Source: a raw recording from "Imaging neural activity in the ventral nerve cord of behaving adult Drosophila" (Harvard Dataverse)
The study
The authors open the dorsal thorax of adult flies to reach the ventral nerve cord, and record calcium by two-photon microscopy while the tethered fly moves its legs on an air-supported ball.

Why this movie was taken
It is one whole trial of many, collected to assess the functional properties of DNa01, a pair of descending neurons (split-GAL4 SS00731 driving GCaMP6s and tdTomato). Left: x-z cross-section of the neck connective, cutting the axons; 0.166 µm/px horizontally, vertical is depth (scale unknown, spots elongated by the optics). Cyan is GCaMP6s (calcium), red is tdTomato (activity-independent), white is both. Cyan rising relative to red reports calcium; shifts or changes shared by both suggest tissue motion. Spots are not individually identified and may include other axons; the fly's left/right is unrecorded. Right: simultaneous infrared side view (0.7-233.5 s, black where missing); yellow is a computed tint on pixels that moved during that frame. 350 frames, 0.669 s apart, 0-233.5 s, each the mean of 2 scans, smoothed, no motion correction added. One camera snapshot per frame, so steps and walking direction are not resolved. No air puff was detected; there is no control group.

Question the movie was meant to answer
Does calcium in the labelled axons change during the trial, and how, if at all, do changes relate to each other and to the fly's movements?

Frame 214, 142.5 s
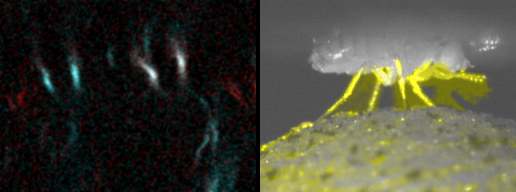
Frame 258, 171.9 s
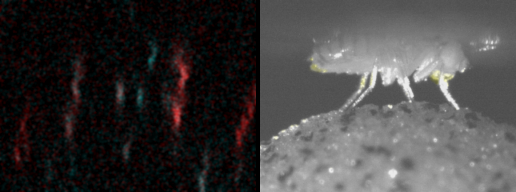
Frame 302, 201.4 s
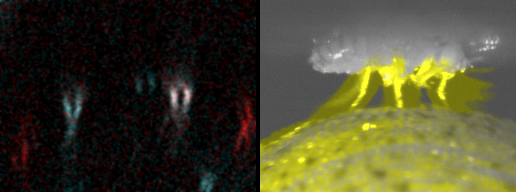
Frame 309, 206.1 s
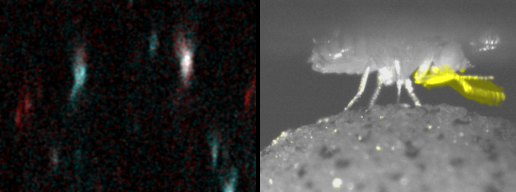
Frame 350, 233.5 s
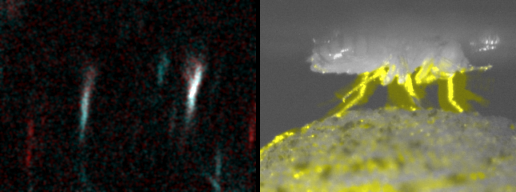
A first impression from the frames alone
A third fibre, deep to the brighter axon, seems to lose GCaMP6s in the long stops and may belong to a second state-dependent pair. The notes treat the deep fibres as steadily GCaMP6s-dominated. Relative to the brighter axon, one deep fibre keeps a nearly constant offset. It is GCaMP6s-dominated at 159.9 and 206.1 s, greyish at 171.9-173.3 s, tdTomato-leaning at 213.4 and 220.1 s, and GCaMP6s-dominated again at 233.5 s. A still deeper neighbour stays GCaMP6s-dominated at 213.4 s, which argues against a general loss. A faint GCaMP6s streak under the dimmer axon (68.9, 139.8, 146.5 s) is also hard to find at 220.1 s. At 86.3 s, after a shorter stop, the deep fibre is still GCaMP6s-dominated, so it may fall more slowly than the main pair. Whether this is another descending fibre, an ascending fibre or a different section is unknown.

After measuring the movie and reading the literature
A third neck fibre also dims during stops
In one fly, a faint deeper nerve fibre beside the two under study also had a lower calcium signal in all ten testable stops over two recordings, but which neuron it is, and whether other flies have it, is unknown.

What is missing comes first: the fibre cannot be identified, two other flies do not show the effect, and the test of whether it is independent of the two main axons is only suggestive.

The fly carries two strong labelled axons, read by the paper as the DNa01 pair. A weaker fibre lies lateral and deep to the brighter one. The first reader suspected that it too loses GCaMP6s in long stops. It does, in 10 of 10 testable stops over two trials of this one fly. A stricter definition of a stop gave 8 of 9, the exception resting on one frame.

After registration on tdTomato and local background subtraction, its GCaMP6s/tdTomato ratio is 2.42 in walking and 0.94 late in stops, while tdTomato does not fall. A shallow fibre measured the same way stays at 3.0-3.1, and the main axons fall about fourfold, so the method finds both stability and change. The ratio follows recent movement with rho 0.83, beyond shifted movement traces and nuisance covariates.

Displacement is the serious rival. The ratio does vary somewhat with tissue shift. But frames with intruding fibres were excluded, the fibre keeps its place and width, and the fall persists at similar depth and in the best-registered frames (2.46 against 1.29). Averaging two scans can double a profile but treats both channels alike. Bleed from an axon with ratio 0.9 cannot give 2.4.

The interpretation is only partly supported. The mirror-side fibre is intermittent and does not fall in stops, so a second state-dependent pair is not shown; the streak under the dimmer axon is too weak to separate from that axon's tail. The fall is shallower than in the main axons, not clearly slower.

Does it follow something other than the main axons? After a long foreleg-grooming stop it brightens as middle and hind legs move and hindleg grooming begins, while the brighter axon stays low. That is one bout with a sideways shift, untestable in the second trial. Once the main axons are removed, the residual link to movement is 0.25 and 0.33, with shift nulls reaching as high in 3.5% and 0.6% of cases. This is a lead.

The paper analyses one left and one right A1 region, and the passages read mention no further axon; its figures could not be seen. Movement-dependent signals are well documented in ascending axons imaged this way (PMC10076225). What remains new is one unidentified fibre in one fly, and the caution that a movement-related signal in this field need not come from the two main axons. Scoring hindleg bouts in all trials of this fly, and single-cell labelling of the line, would be the next tests.

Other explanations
1. A different fibre brought in by displacement (about 10%). For: the tissue jumps in depth, another grey fibre enters at about x=160 in displaced stop frames, and the ratio has some dependence on displacement. Against: those frames were excluded; place and width are kept; tdTomato is not lower; the fall is graded, survives fit >0.9, matched depth and covariates.
2. Bleed from the brighter axon or haze from deep GCaMP (about 5%). For: this corner has cyan haze. Against: the fall survives local subtraction, and an axon with ratio 0.9 cannot raise the fibre to 2.4. Untested: partial optical overlap of two fibres.
3. Processing (under 3%). Averaging 2 scans doubles profiles but treats both channels alike; well-registered frames give the same result. Smoothing, gamma and fixed contrast also act on the shallow fibre, which is flat; saturation is 0.03%. Bleaching is excluded by recovery.
4. Identity: a branch or second profile of a labelled descending cell, or another descending cell (cannot be excluded; for: main axons explain R2 0.49-0.58). An ascending or sensory-type axon tracking leg movement (cannot be excluded; for: the frame 334-344 rebound, one bout). I cannot rank these with confidence.

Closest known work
Nearest opened: PMC6197219 (passages), the same data, which reports the main A1 axons' link to locomotion. What is left as new is only that a third, unidentified fibre in one fly behaves similarly.
PMC10076225 (opened, passages): ascending neurons in the same kind of neck cross-section mostly encode walking, others resting or foreleg-dependent states. Same kind of signal; differs in the lines used, and does not identify this fibre in SS00731.
PMC6019073 (opened, passages): lists SS00731 as targeting DNa01; the passages seen do not describe extra cells.
PMC9605690, PMC12778575, PMC12279373 (not opened; abstract openings only): descending populations and steering cells during walking.

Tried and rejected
- Mirror fibre as partner: intermittent, no fall in stops.
- Streak under the dimmer axon as a fibre: too weak.
- Slower fall than the main pair: shallower, not clearly slower.
- Foreleg grooming lowers it more than quiet standing: 0.86 [0.61-1.08] against 1.45 [1.18-1.70] at stop age 5-8 frames; second trial 0.88 (2 frames) against 1.39. Few bouts; later than 8 frames the intervals overlap (0.73 [0.39-1.13] against 1.12 [0.80-1.39]); not claimed.
- Independence from the main axons: residual link to movement only modest.
- Hindleg rebound in the second trial: not testable, one usable frame.
- Linear regression on the brighter axon's ratio in the second trial: almost no gain. The rank regression on movement was chosen after seeing this.
- Other flies: fly4 lateral deep fibres flat; faint cyan spots near the brighter axon in fly3/fly4 too weak to read.

